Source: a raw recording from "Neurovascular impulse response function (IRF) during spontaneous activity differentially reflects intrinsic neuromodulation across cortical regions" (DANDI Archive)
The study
The authors use widefield imaging of dorsal cortex in awake, head-fixed mice to ask whether the coupling between spontaneous neuronal activity and blood signals depends on neuromodulators. Pupil size, whisking and body movement track arousal.

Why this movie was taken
It is one of many resting-state recordings, not chosen for what it shows; others include mutant-sensor controls and noradrenergic receptor blockade. A female Thy1-jRGECO1a mouse with an implanted cannula is filmed through a window over one hemisphere, anterior up, with no stimulus. The three panels show the same field: left, neuronal calcium (jRGECO1a); middle, norepinephrine (GRAB-NE); right, total haemoglobin (blood volume). Each pixel is shown as change from its clip median, brighter being more; black is outside the exposed cortex. Frames are 0.3 s apart, 0 to 54 s, from a 10-min recording; in the middle and right panels every second frame is interpolated. Pupil diameter has brief maxima in the 2-s bins from 16 and 38 s. Single cells are not resolved. Fluorescence was corrected for haemoglobin absorption, but vessel artefacts can remain; motion and bleaching were not corrected for this clip. Images are smoothed; spatial scale not recorded.

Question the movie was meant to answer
How do neuronal calcium, norepinephrine and blood volume vary across the cortex and relate to one another during spontaneous activity and changes in arousal?

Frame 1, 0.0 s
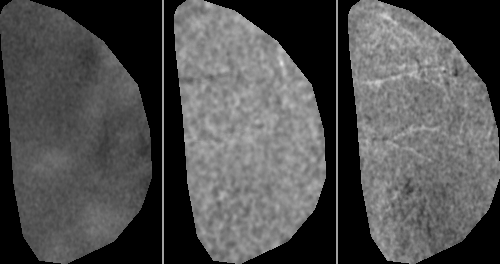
The dorsal cortex is a sheet of neurons whose local activity, brainstem input and blood supply are being read together. Thy1-driven jRGECO1a is expressed mainly in excitatory neurons, so its signal pools calcium from many somata and neuropil. GRAB-NE reports extracellular norepinephrine, released by widely branching locus coeruleus axons, whose firing is known to rise with arousal. Total haemoglobin tracks blood volume, which is set largely by arterial and arteriolar diameter. In other work, local activity dilates these vessels with a lag of about a second, whereas norepinephrine can constrict them; the experiment asks how the two influences combine without a stimulus.

At the start, neuronal activity is modest and uneven: calcium is slightly higher in a posteromedial patch, in a lateral band and near the posterior margin, and lower in neighbouring anterolateral and lateral territory. This suggests regional populations fluctuating separately rather than one cortex-wide event. Norepinephrine is nearly uniform and only about half a percent above its clip median, giving no sign of a surge; the thin dark anterior line matches a vessel and is probably residual absorption. Blood signal is raised along branching surface vessels whose trunks run to the midline, which makes them probably draining veins rather than arteries, while posterior cortex holds somewhat less blood. Because blood lags activity, this pattern may reflect events before the clip.

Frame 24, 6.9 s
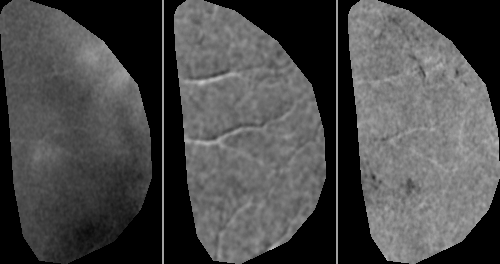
Cortical populations keep switching activity among regions within about a second, while norepinephrine shows no sustained surge. Neuronal calcium falls sharply in anterolateral cortex at 2.4 s, then in posterior cortex at 3.6 s. By 4.5 s central and posterior populations are active and lateral cortex is quiet. Broader but weak activations pass at 5.4 and 6.6 s, as some body movement is recorded (4 to 6 s), and now anterolateral and posteromedial patches are active while posterior cortex is low again. Shifting thalamocortical and corticocortical drive probably produces this patchwork.

Blood volume drops widely at 2.4 s, rebounds by 3.6 s, most strongly in posterior cortex, then dips and rises again by 6.6 s. Posterior calcium only flickered before the rebound, low at 0.6 s and near its median at 1.2 s, and posterior activity at 4.5 s brings no comparable rise, so a delayed local dilation is poorly supported. Swings this fast and widespread may include movement, breathing or pulse, because blood is sampled only every 0.6 s.

Vessels in the norepinephrine map reverse contrast and show paired light and dark edges, indicating small brain shifts or residual absorption rather than transmitter release.

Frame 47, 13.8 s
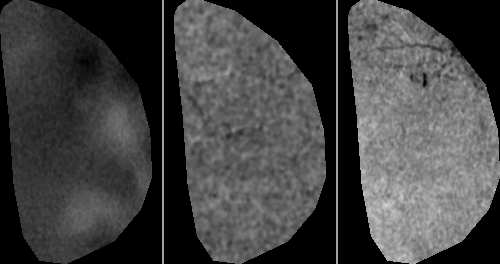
Lateral cortex repeatedly becomes active, and its arteries probably fill about a second later. Neuronal calcium rises posterolaterally at 8.1 s and more broadly along lateral cortex at 10.2 s; branching lateral vessels then gain blood at 9.3 and 11.4 s. These branches brighten without paired dark edges, so real dilation is more likely here than in the edge-striped vessels. Local coupling cannot be the whole explanation, because blood volume falls and rises across the cortex, and anterolateral vessels also fill at 11.4 s after low local calcium. A shared vascular oscillation or movement may add to it.

Norepinephrine shows no sustained surge. Its signal runs opposite to blood volume without visible lag, and vessels darken sharply at 11.4 s, so residual haemoglobin absorption explains this better than transmitter-driven constriction.

By 13.8 s lateral and posterior populations are active while anterolateral neurons are quiet; blood is lower anteriorly, consistent with its low calcium at 12.6 s.

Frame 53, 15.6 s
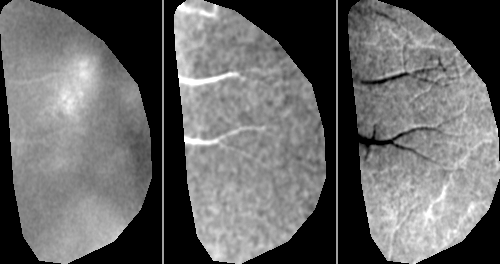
Cortex switches from a shifting patchwork to a near-global activation as the mouse moves (body movement is more than twice its median in the bin from 14 s), just before the pupil maximum in the bin from 16 s. Posterior neurons peak first, at 14.7 s. Calcium then rises across most of the cortex by 15.3 s and concentrates in a previously quiet anterior band at 15.6 s, plausibly sensorimotor territory, while a lateral strip lags.

Norepinephrine between vessels rises from about half a percent below its median at 15.0 s to about 0.7% above it at 15.6 s. Tissue blood volume is rising too, so this rise is not simply mirrored absorption; release is plausible, though movement and spill of the calcium indicator into this channel could contribute. The brightest signal follows medial vessels that darken in the blood map and also show faintly in calcium, so that part is mainly residual absorption or motion.

Those vessels taper away from the midline, as veins draining to the sagittal sinus would; they begin to darken at 15.0 s, before the widespread calcium rise, so movement-related pressure could be emptying them, though brain shift may contribute. Posterolateral branches fill within about a second of the posterior activity, consistent with local dilation. The anterior burst is too recent to explain the blood change.

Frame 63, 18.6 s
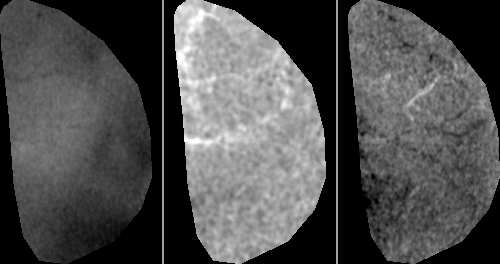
The burst brings a widespread norepinephrine-sensor rise and a brief arterial response, after which cortex becomes quiet and loses blood. Calcium is strongest in anterior-central cortex at 16.2 and 16.8 s, with a second posterolateral focus at 16.2 to 16.5 s, then fades to near its median by 18.6 s, with lateral and posterior neurons quietest. Beside the larger focus, a tortuous branching artery begins filling at 16.5 s, is brightest near 17.4 s and is narrowing or emptying by 18.6 s, the roughly one-second lag expected of local neurovascular coupling. The posterolateral focus brings no comparable filling, so coupling differs regionally. Medial veins largely regain blood by 16.2 s but darken again at 16.8 s, suggesting repeated pressure or movement effects.

GRAB-NE between vessels peaks near 1.4% at 16.2 s, together with calcium and the pupil, and while blood volume is high, so mirrored absorption cannot explain it. Spill of the red calcium indicator into the green channel, 3 to 9% of that signal in a similar system [PMC11177117], would add only a few tenths of a percent. Widespread release is therefore plausible, but not proven: a sensor that cannot bind norepinephrine rises as much in another mouse of this dataset, and inert GFP rises about 1% at locomotion onset [PMC12119086]. GRAB-NE falls by 17.4 s and rises again, less, at 18.6 s as blood falls. Lateral blood is already low by 18.0 s; norepinephrine released with the burst could constrict vessels here, but pressure and withdrawn dilation are alternatives.

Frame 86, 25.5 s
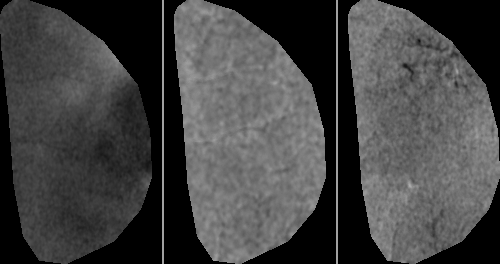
Cortex leaves the post-burst state: blood volume rebounds and neurons return to regional activity, while the norepinephrine signal flickers rather than staying raised. GRAB-NE between vessels falls below its median at 19.2 s, rises to about 0.7% at 19.8 s, returns to its median at 20.4 s, and keeps alternating within half a percent or so. Blood hardly changes between 19.2 and 19.8 s, so absorption alone explains this poorly, but reversals within 0.6 s do not look like a release lasting seconds.

Tortuous posteromedial vessels lose blood from 18.6 s, most sharply at 19.8 s, without paired edges, probably constricting arteries. Blood is low almost everywhere at 20.4 to 21.0 s and high by 22.2 s, then swings again, high at 24.0 and low at 25.2 s. Fading noradrenergic constriction could contribute to the first rebound, but edge-striped vessels show that movement does too, and it starts before calcium rises modestly at 22.5 s.

Small lateral populations activate at 19.8, 22.2 and 24.3 s. Lateral blood is modestly higher at 25.5 s, while anterolateral vessels darken after a local calcium low at 24.3 s, both consistent with delayed local coupling.

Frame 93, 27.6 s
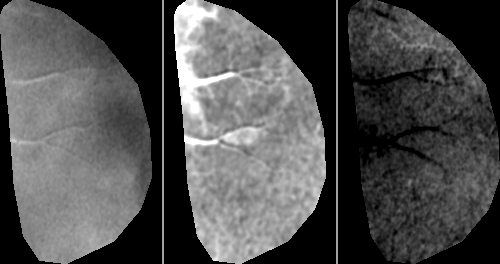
Cortex enters a second near-global event during a modest movement bout: neurons activate widely while the draining veins lose blood. A posterolateral population is active repeatedly from 26.1 to 27.3 s without clear local filling; then calcium rises across most of the cortex by 27.6 s, leaving a lateral area low.

Blood volume is high at 26.1 to 26.4 s, lower centrally by 27.0 s and low almost everywhere at 27.6 s. The medial vessels darken most, and their tributaries join into trunks toward the midline, supporting the venous reading. Emptying within about 0.6 s, no later than the calcium rise, is too early for neurovascular coupling; raised intracranial pressure or brain pressing on the window could squeeze these thin-walled veins.

GRAB-NE is brightest along the midline and these veins, mirroring blood loss, so residual absorption or motion dominates. A weaker rise in lateral and posterior tissue could include release, though blood is falling there too and the pupil has hardly widened. Veins also show in calcium, so part of its rise may be artefact.

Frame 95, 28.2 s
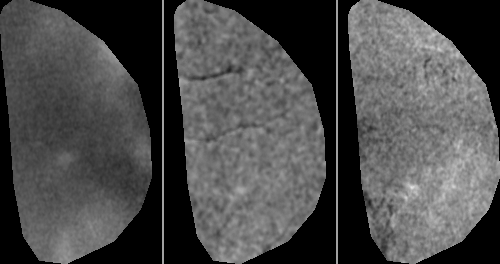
The second event subsides almost as fast as it began: the draining veins refill, and the neurons return from widespread to regional activity. The medial veins, nearly empty of blood signal at 27.6 s, are close to their median by 28.2 s. Such rapid reversal fits released pressure or the brain settling back after movement better than active vessel-wall relaxation.

GRAB-NE falls to near its median over the same 0.6 s, and the veins lose their bright contrast as they refill. A rise this brief, opposite to blood, favours residual absorption or motion over release, unlike the rise during the first burst, which came with high blood volume.

Posterolateral and posterior cortex is the most active at 27.9 s, with a small lateral focus, then calcium drops; at 28.2 s central cortex and a posterolateral band are quiet, while anterolateral neurons are modestly active. Blood is now highest in posterolateral cortex, so the repeated activity there from 26.1 to 27.3 s, which had no clear vascular response, may be producing delayed dilation, though venous refilling could contribute.

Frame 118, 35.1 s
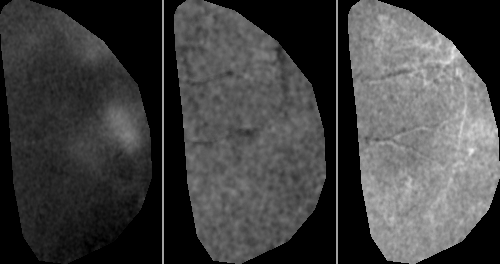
The second event briefly resumes before neuronal activity settles into lateral cortex, where blood volume appears to follow. At 28.8 to 29.1 s calcium rises widely again, with central and posterolateral foci, and the medial veins darken once more. GRAB-NE rises by about 1.2% between vessels, also in posterolateral cortex where blood is raised; mirrored absorption cannot account for that, so release is plausible, but it is over by 29.4 s. Posteromedial vessels darken without paired edges at 28.8 to 29.4 s, probably constricting arteries, as after the first burst.

A lateral calcium focus at 30.6 s then precedes higher lateral blood at 31.8 s. After a widespread calcium rise at 31.8 s, lateral populations activate strongly at 33.6 s, joined by central ones at 33.9 s, while anterolateral neurons fall nearly silent. Blood is lowest at 33.6 s, especially in tortuous anterolateral vessels, probably constricted arteries. By 35.1 s lateral neurons are still active and the tissue and a long lateral artery have filled, consistent with coupling lagged by about a second. Because blood rises cortex-wide while most neurons are quiet, a shared vascular rebound probably contributes.

At the blood minimum GRAB-NE shows a sharp ring around anterior cortex, gone by 35.1 s except for faint dark traces. Widely branching noradrenergic axons should not release along such a contour. The ring brightens as blood falls and darkens as it rises, so it probably marks a fixed edge in the tissue or window where absorption is corrected differently. No sustained norepinephrine rise explains the vascular swings.

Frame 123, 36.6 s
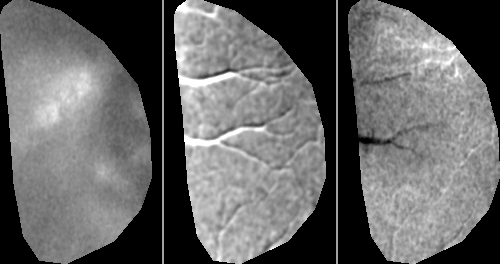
Cortex enters a third near-global activation as a strong movement bout begins (body movement is more than three times its median in the bin from 36 s), shortly before the pupil maximum in the bin from 38 s. An anterolateral population fires briefly at 35.4 s. Calcium then rises in posterior cortex at 36.0 s, concentrates posterolaterally at 36.3 s and spreads by 36.6 s, peaking in an oblique anterior-central band while a lateral strip lags. This repeats the posterior-to-anterior order of the first burst, suggesting a recurring brain-state transition.

The medial veins darken by 36.0 s, before the widespread calcium rise, so pressure or movement explains this better than neurovascular coupling. Anterolateral vessels fill again by 36.6 s, about a second after the local focus, consistent with arterial dilation.

GRAB-NE veins are dark with the blood map at 36.0 s, then bright with paired edges at 36.6 s; brain shift therefore contributes beyond mirrored absorption. Between vessels GRAB-NE rises from about 0.7% below to 0.8% above its median while blood also rises, so mirrored absorption does not explain it. Release is plausible, as in the first burst, but movement could contribute and only persistence would strengthen the case.

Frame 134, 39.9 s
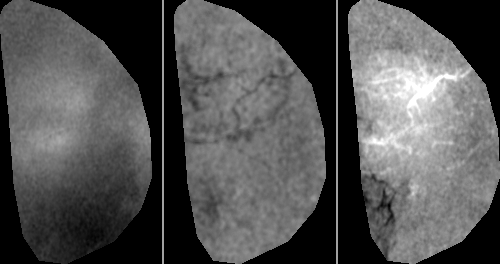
The third activation becomes a strong, seconds-long burst followed by the clearest local vascular response so far. After a lull at 37.2 s, anterior-central neurons stay highly active from 37.5 to about 39 s, alongside movement and the pupil maximum, with posterolateral recruitment; by 39.9 s calcium has collapsed posteriorly. The tortuous artery seen after the first burst begins filling at 37.8 s, and the tissue around it holds most blood at 39.6 s, about two seconds after the plateau begins. This repeat strengthens the case for local neurovascular coupling. The medial veins empty again, then refill by 39.9 s.

Posteromedial vessels meanwhile darken progressively from 39.0 s without paired edges, probably arteries constricting, as after the first burst. GRAB-NE there is about 1% up while they begin to darken and back to its median or below by 39.6 s, so noradrenergic constriction is possible but not specific to this region; surround inhibition or diverted flow are alternatives.

GRAB-NE drops at 37.2 s, then stays near 1% above its median between vessels from 37.8 to 39.0 s, falling with calcium by 39.6 s. Blood is falling at first but rising by 39.0 s while GRAB-NE is still high, so simple mirroring fails. Calcium-indicator spill and movement can add to it, leaving release the likeliest part but unproven; dark arteries at 39.9 s reflect residual absorption.

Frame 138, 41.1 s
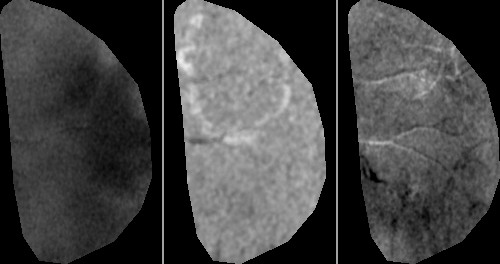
The third burst ends, and cortex enters another low-activity, low-blood state, with a second and smaller norepinephrine-sensor rise, much as after the first burst. Anterior-central calcium fades by 40.2 s. A lateral population fires briefly at 40.5 s, then neurons are quiet nearly everywhere, especially laterally. The tortuous artery and surrounding tissue lose blood progressively through 41.1 s, as expected if dilation is withdrawn after local activity stops. The medial veins stay filled while posterior and lateral blood falls, so arterial constriction is likelier than the earlier venous squeezing.

GRAB-NE, back at its median when the burst ended, rises between vessels to about 0.9% by 40.8 s. Neurons are quiet and movement has stopped, so calcium-indicator spill and movement cannot explain it, but blood is falling, so absorption can. The nearly empty posteromedial artery has no matching bright trace, so mirrored absorption may not explain everything and release is plausible. Norepinephrine, from this rise or from the burst itself, could reinforce constriction, but that artery darkened before this rise. The anterior ring returns at 41.1 s as blood falls, a reminder that part of this signal follows absorption; persistence will be the test.

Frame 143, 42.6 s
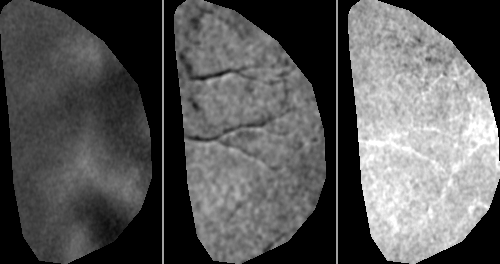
The post-burst constriction gives way to a cortex-wide vascular rebound, as it did after the first burst, while norepinephrine subsides and regional neuronal activity resumes. Blood volume is lowest at 41.4 s and then climbs steadily through 42.6 s. The emptied posteromedial artery refills by 42.3 s, and a branching posterolateral vessel turns from dark to bright without paired edges, so relaxing arteries probably drive the refilling. Lateral tissue leads from 41.7 s, about a second after its brief firing at 40.5 s, consistent with local coupling. Elsewhere calcium is low as blood rises; the strong posterolateral activation at 42.3 s comes too late to start the rebound. Anterolateral blood lags after its burst.

GRAB-NE and its ring fade by 42.0 s, so the suspected release lasts little over a second and fails the persistence test. Waning noradrenergic constriction could aid refilling, but the opposite course of blood, and veins that darken even in calcium, make residual absorption at least as likely.

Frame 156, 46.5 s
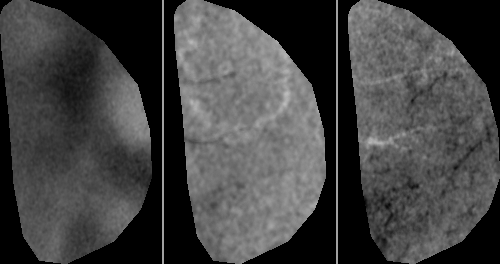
The rebound dissolves into alternating arterial filling and constriction without another cortex-wide neuronal burst, so vessel tone here does not depend on one. Blood volume falls from 42.6 to 43.8 s, recovers broadly at 44.4 s, then falls again. From 45.3 s the lateral and posteromedial arteries darken progressively through 46.5 s while the medial veins fill, peaking at 45.9 s. These opposite courses argue against uniform squeezing or absorption change and strengthen the case for arterial constriction.

Neuronal activity meanwhile hops among regions: a lateral focus at 43.2 s, a more posterior lateral one at 45.3 s, posterior and anterolateral populations at 45.9 s, and a strong lateral focus at 46.2 to 46.5 s. The artery beside the 45.3 s focus darkens rather than fills, so brief local activity does not reliably override shared vascular tone.

GRAB-NE is below its median at 45.0 to 45.6 s and rises to about 0.8% only at 46.2 s, after constriction starts, then declines again as the anterior ring brightens with falling blood at 46.5 s. Norepinephrine therefore probably did not initiate it; release remains uncertain.

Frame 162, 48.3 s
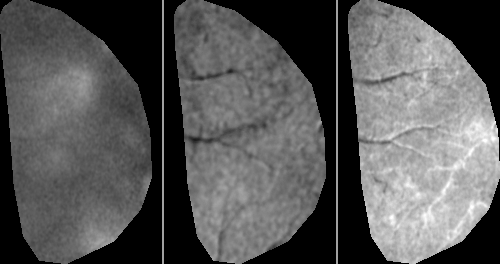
Constriction gives way to a strong arterial rebound, led by lateral cortex. The lateral population active at 46.5 s is quiet by 46.8 s, when blood volume is lowest; nearby tissue begins to fill at 47.1 to 47.4 s, about a second after activity, as local coupling predicts. The lateral artery and its branches then switch from dark to bright by 48.0 s, and blood rises cortex-wide by 48.3 s, while the posteromedial artery lags. Central and posterior neurons become active only from 47.4 s, so a shared release of vascular tone probably adds to local dilation.

The medial veins do the reverse, darkening as arteries fill. Because they also darken in calcium and GRAB-NE, brain shift or pressure probably contributes.

GRAB-NE peaks at 47.4 s, after the blood minimum, then drops below median by 48.3 s. That offset argues against pure absorption, but the anterior ring rises and fades with it, so release remains unproven; waning noradrenergic constriction is only a possible contributor.

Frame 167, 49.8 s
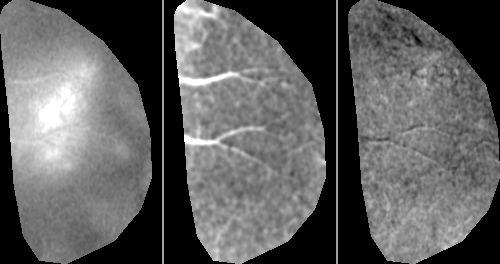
A fourth strong neuronal burst begins in anterior-central cortex while the vascular rebound is already reversing. Calcium falls to a lull at 48.9 s, rises anteriorly at 49.2 s, then forms an intense oblique focus at 49.5 s. By 49.8 s a smaller focus behind it has joined, while lateral activity stays weaker. This spread runs from front to back, so the posterior-to-anterior order suggested earlier is not a fixed rule. Local recurrent excitation probably amplifies the burst. Body movement in the bin from 48 s is as strong as in the third burst, yet the pupil hardly widens, so this looks more like motor-related activation than a large arousal shift.

Blood volume peaks at 48.6 s and declines steadily as the lateral artery loses its filling. The decline starts before the burst, so waning dilation or shared vascular tone explains it better, and any local hyperaemia has yet to appear.

GRAB-NE brightens mainly in the medial veins, even at 49.2 s when these veins are also bright with blood. Mirrored absorption alone therefore fails; brain shift is likely. Tissue stays within about 0.3% of its median despite the strong calcium burst and the movement, so neither automatically lifts this signal, and there is no clear sign of release.

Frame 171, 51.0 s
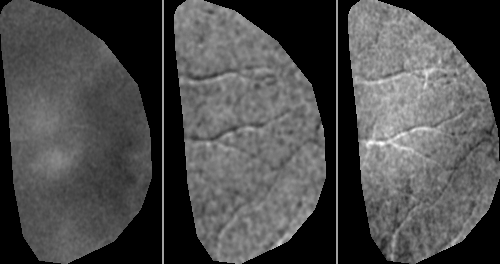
The fourth neuronal burst collapses, and a weak local hyperaemia now follows. Calcium splits at 50.1 s into an anterior-central focus and one behind it, with weaker lateral recruitment. Most activity has faded by 50.4 s, flickers up at 50.7 s, and at 51.0 s cortex is quiet, especially laterally, except that the population behind the burst stays weakly active.

Blood volume begins rising in anterior-central cortex by 50.4 s and is still raised at 51.0 s, about a second after peak calcium. This again fits local coupling, but the tissue gains only about a quarter of the blood it gained after the third burst, and the tortuous artery does not visibly refill, perhaps because this burst was shorter or because shared vascular tone was falling. Lateral and posteromedial tissue and vessels meanwhile lose blood, so the response is regional; surround constriction or diverted flow is plausible.

The medial veins refill as their GRAB-NE signal turns from bright to dark, so residual absorption and brain shift dominate there. Tissue GRAB-NE stays near its median, so constriction posteromedially needs no evident norepinephrine surge.

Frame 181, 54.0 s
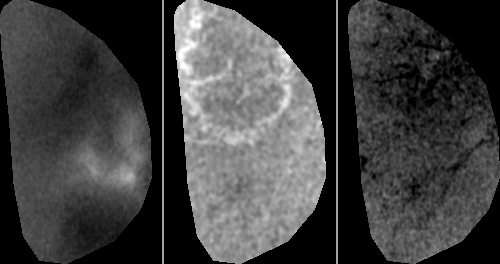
The fourth burst's hyperaemia fades, and cortex returns to regional firing before ending in widespread blood loss. The blood rise has shrunk to a weak anterior-central remnant by 51.6 s, and the medial veins have darkened by 51.9 s. A lateral population is active at 51.9 to 52.2 s, and nearby tissue gains blood at 52.8 to 53.4 s, again consistent with lagged local dilation. Stronger posterolateral firing at 52.5 s brings no comparably distinct filling.

By 54.0 s lateral neurons are strongly active while anterolateral and posterior neurons are quiet. Blood is low everywhere, most in anterior cortex, and the long lateral artery is dark, probably constricted. This repeats the state near 33.9 s; shared vascular tone evidently overrides local activity, whose dilation may yet follow.

GRAB-NE rises to about 1% between vessels at 51.6 s, when blood is at its median and neurons are quiet, stays above 0.6% until 52.8 s, subsides by 53.4 s and rises again at 54.0 s. The first of these rises is therefore hard to explain by absorption or by calcium-indicator spill, and a release lasting over a second, two seconds after the burst, is plausible. It precedes the blood low at 52.2 s, so a noradrenergic contribution to that fall is possible. The rise at 54.0 s comes with falling blood and the returning ring, so absorption is likelier, and the clip ends before persistence can be tested.

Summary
Excitatory cortical neurons alternated between regional firing and brief, widespread bursts, while blood volume combined lagged local dilation with cortex-wide swings. Patchwork activity (0 to 14 s) gave way to bursts near 15 to 17, 27.6 to 29, 36 to 39 and 49.5 s, all during recorded body movement; only the first and third came with clear pupil maxima. In those two, anterior-central activation was followed one to two seconds later by filling of a tortuous artery (16.5 to 18.6 and 37.8 to 40.2 s); after the fourth, only nearby tissue gained a little blood (50.4 to 51.0 s). After the two pupil-associated bursts, cortex became quiet and blood fell, then rebounded by 22.2 and 42.6 s. Arteries also constricted without a preceding large burst (46.5 s), and blood was low everywhere at 54.0 s despite lateral firing. Tissue GRAB-NE rose by 1 to 1.5% with the first and third bursts (16.2 s; 37.8 to 39.0 s), partly while blood was also raised, and more briefly at 18.6, 28.8, 40.8 and 51.6 s. Release from locus coeruleus axons is plausible, but a non-responding sensor shows rises of similar size. Medial veins emptied rapidly around several bursts, probably through pressure or brain movement.

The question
Partly. Calcium varies most by region. Once the cortex-wide mean is removed, blood follows calcium locally by 0.6 to 1.2 s (correlation near 0.8 anterior-centrally, 0.6 laterally and posteriorly); cortex-wide blood follows weakly (0.35 at best). Shared swings can override local firing, as at 54.0 s; in other work such global blood signals track pupil size [PMC4922613], and at this sampling some may be breathing or pulse. GRAB-NE tracks calcium (0.5) more than inverse blood (-0.15), so it is not simply mirrored absorption. Indicator spill [PMC11177117] and movement still limit it: a mutant sensor in another mouse reached nearly 2% during movement. Noradrenergic constriction after bursts fits the blood falls at 18.6 to 21 and 40.8 to 41.4 s, but constriction at 46.5 s began before any rise. In a recording of this mouse under noradrenergic blockade, cortex-wide blood followed calcium more tightly (0.6 at about 1.2 s), as expected if norepinephrine opposes local dilation, but its bursts differed, so neuromodulator-dependent coupling is not established here.

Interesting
1. Posteromedial arteries lose blood during or after the three earlier movement-linked events (19.8, 28.8, 39.6 s), twice while the anterior-central artery fills or stays filled. This could be surround inhibition, diverted flow or regional noradrenergic constriction. Moderately sure of the pattern, unsure of the cause. Two-photon diameter and flow measurements, with local adrenergic blockade, would separate these.

2. Medial veins darken within about 0.6 s, sometimes before the widespread calcium rise (15.0, 36.0 s). Movement may raise intracranial pressure and squeeze them, probably shifting blood or cerebrospinal fluid. Fairly sure the timing is too early for neurovascular coupling; brain shift remains possible. Pressure recording, depth-resolved imaging and motion tracking would test it.

3. A sharp GRAB-NE ring in anterior cortex appears whenever blood volume is low (21.0, 33.6, 54.0 s) and turns dark when it is high (37.2 s); its contrast follows blood inversely (correlation -0.85), and the same outline recurs in another recording of this mouse. It is probably a fixed edge of sensor expression, tissue or window where absorption is corrected differently, not release. Sure it recurs, unsure what the edge is. Post-mortem expression maps and optical coherence tomography beneath the window would help.

